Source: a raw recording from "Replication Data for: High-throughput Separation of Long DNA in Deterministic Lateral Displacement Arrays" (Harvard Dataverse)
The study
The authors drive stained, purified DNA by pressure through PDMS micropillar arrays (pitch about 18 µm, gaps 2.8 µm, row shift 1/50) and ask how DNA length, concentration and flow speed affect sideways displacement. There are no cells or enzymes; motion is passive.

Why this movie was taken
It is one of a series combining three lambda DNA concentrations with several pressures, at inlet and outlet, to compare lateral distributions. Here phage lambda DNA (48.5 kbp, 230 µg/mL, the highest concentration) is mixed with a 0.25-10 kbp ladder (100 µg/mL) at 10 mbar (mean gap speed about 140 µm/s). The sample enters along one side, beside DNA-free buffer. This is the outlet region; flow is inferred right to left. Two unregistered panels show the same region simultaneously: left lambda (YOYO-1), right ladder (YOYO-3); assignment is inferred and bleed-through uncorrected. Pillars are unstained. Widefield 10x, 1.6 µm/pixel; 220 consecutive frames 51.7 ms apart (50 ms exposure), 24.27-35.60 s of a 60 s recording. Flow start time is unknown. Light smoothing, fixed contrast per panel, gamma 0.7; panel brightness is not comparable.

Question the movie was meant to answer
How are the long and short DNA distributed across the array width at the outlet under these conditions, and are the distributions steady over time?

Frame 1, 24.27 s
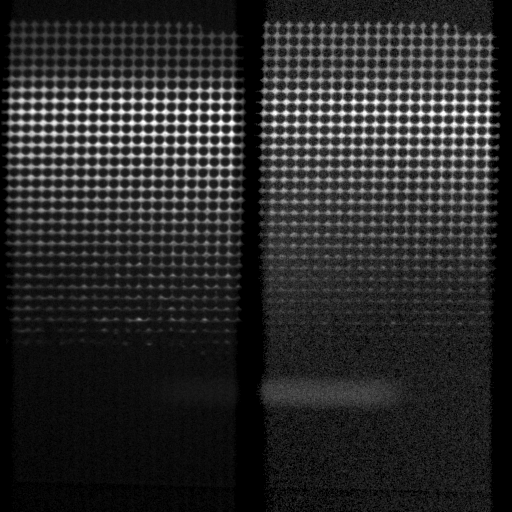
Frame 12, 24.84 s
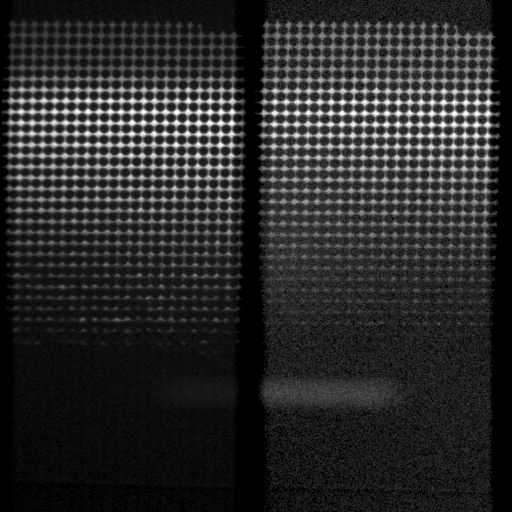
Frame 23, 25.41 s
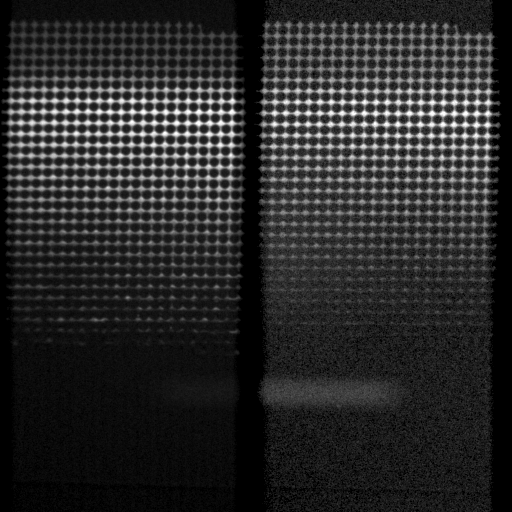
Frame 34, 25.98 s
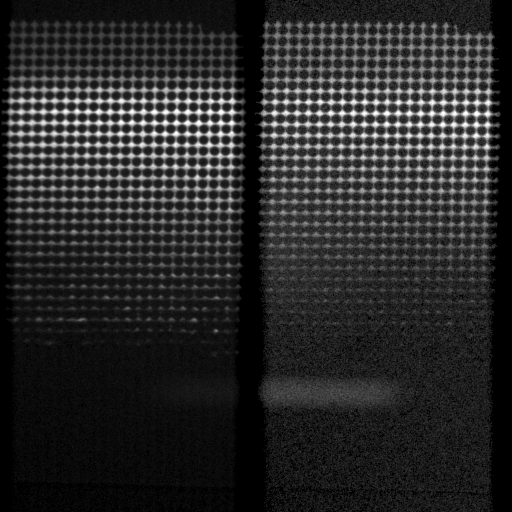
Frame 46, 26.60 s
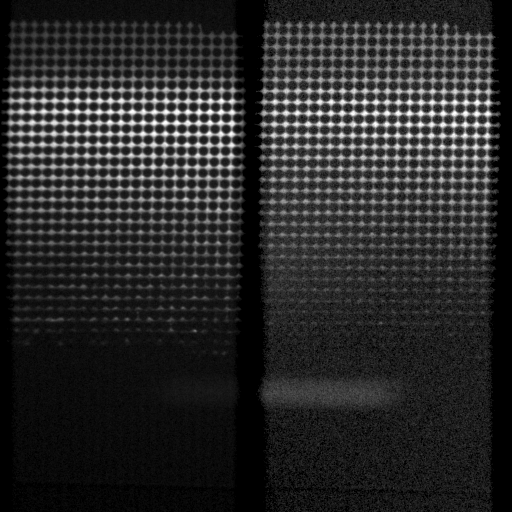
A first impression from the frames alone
Links between neighbouring lanes look commoner upstream, as if many lanes cross in the same zone. Seen: throughout the movie, thin lambda signal in the connecting gaps is clearer in the upstream part of the middle and outer lanes. Downstream, the same lanes look more like separate strings. The hand-off site lies in the upstream zone. Inference: if DNA were spread evenly across each lane, crossing should look alike at every pillar, because each row sheds the same small share of fluid. A common crossing zone would need DNA concentrated in a band with the lane period, imprinted at the inlet or by repeated partial bumping. Uneven focus or illumination could mimic this.

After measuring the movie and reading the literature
Long DNA changes lanes more in one zone
In a pillar array that sorts DNA by size, the signal linking neighbouring lanes is about twice as strong in the upstream part of the view as downstream, in every middle lane measured; the stepped side walls are a plausible but untested cause.

Seen: the array should leak equally from lane to lane at every pillar, yet the links between lanes are stronger upstream. All 12 of 12 middle lanes show it in each panel (lambda 0.13 to 0.26, ladder 0.10 to 0.25), in four time blocks and in 220 of 220 single frames without averaging or gamma correction, so processing did not create it. In outer lanes it appears as bursts: in the lanes from y=275 outwards, 0-17 burst frames over the ten downstream columns against 109-292 upstream; lanes nearer the middle show the same trend less sharply.

Against: the lambda panel is blurred at its left edge and its top lanes also change x1.20. Dividing by those lanes leaves x1.58 in the lambda panel and x2.09 in the ladder panel, still 12 of 12 lanes. Optics therefore contributes but is unlikely to explain all: top ladder lanes change only 8% in the same columns.

The trend repeats in 2 of 2 testable other movies of 4 opened. With dilute lambda at 100 mbar, links in the four brightest lanes have 0-10 bright frames downstream and 13-121 upstream, so crowding is not needed. At 500 mbar it is weaker, x1.41 after correction. All movies view nearly the same array phase; the decisive stage shift and uniform-dye tests could not be run.

Cause, untested: the reader's inlet-imprinted narrow band should sweep across each lane; the lambda gap centroid shows no such sweep. I favour the side walls, at about 45%. Both walls step by one row near x=200 px, inside the strong-link zone. A Darcy estimate not fitted to the links predicts crossing flow x2.5-3.4 higher there than downstream in middle lanes. Stronger crossing flow would raise the local cut-off size and let long DNA through. But the shape test went against this: a straight line fits better in 24 of 24 main-movie lanes, and links do not fall beyond the step. The outermost lanes peak about three pillars downstream of it. An outlet effect or residual shading remains possible.

The source paper, in the text and captions read, does not report this. The nearest known work opened is a DLD review describing periodic variation of the cut-off along channels with uncorrected side walls (PMC7770818). What remains new is only the observed link gradient for long DNA in a wide, N=50 array; its attribution to the walls is a hypothesis. Shifting the stage by 25 pillars, with uniform dye as control, would settle it.

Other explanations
1) Uneven focus, shading or gap width across the view: contributes for sure; about 25% as main cause. For: lambda-panel blur, x1.20 and x1.35 in top lanes, near-linear profiles, camera at the same array phase in all movies. Against: ladder top lanes change 8% while middle lanes in the same columns change x2.3, and dilute link bursts go from 0-10 to 13-121 frames. 2) Narrow DNA band with the lane period, imprinted at the inlet (reader): about 10%. For: would give a common phase. Against: the lambda gap centroid drifts equally in middle lanes (0.35-0.39 px) and top lanes (0.38 px), whereas a sweeping narrow band should move about 0.6 px (my estimate); only the lowest ladder lanes drift more, by about 0.2 px. Diffusion during minutes of transit should erase an imprint (estimate). 3) End-of-array or outlet effect tilting flow near the exit: about 15%, raised because the rise continues past the step; not testable here. 4) Crowding or elastic flow: about 5%; dilute lambda shows it too. Bleed-through may make the ladder panel's middle-lane signal (lane profiles correlate r=0.95), so that panel is an optical control, not proof that ladder DNA behaves like lambda.

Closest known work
Nearest: PMC7770818 (DLD review 2019; opened, passages read). Without side-wall correction, the cut-off diameter varies periodically along the channel, highest where wall pillars are absent, giving intermediate zigzag/displacement modes; weaker as the array widens (its ref. 32, not opened). Same: the proposed mechanism and wall period. Differs, and left as new: a link gradient of long DNA at N=50 in about 28 lanes, and that only as an observation. PMC6110767 (opened): crossing-lane width follows local velocity ratio and position, in sieve-based devices; no DNA. PMC11506467 (opened): unmodified walls disturb streamlines and cut-off nearby; cells. PMC10972160 (opened): wall obstacles can induce a lateral pressure that changes the in situ critical diameter. PMC10603618 (DNA waves; opened, no match for wall terms). PMC6288093 (opened, no match).

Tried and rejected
Darcy against straight line: the line wins in 24 of 24 main-movie lanes; at 500 mbar the Darcy model wins in 5 of 12 and 8 of 13, falling to 5 of 12 and 0 of 13 after top-lane correction. Normalising by upper, lower or mean lane signal: same direction. Swept-band centroid: no sweep in the lambda panel. Time drift: none. Direction of transport through links: cross-correlation peaks near zero lag, not established. Steps in the 500 mbar map near y=240: lattice misfit or real row irregularity, not interpreted. A crossing front sharpening steadily towards the wall was not clearly found. First script failed on an import.

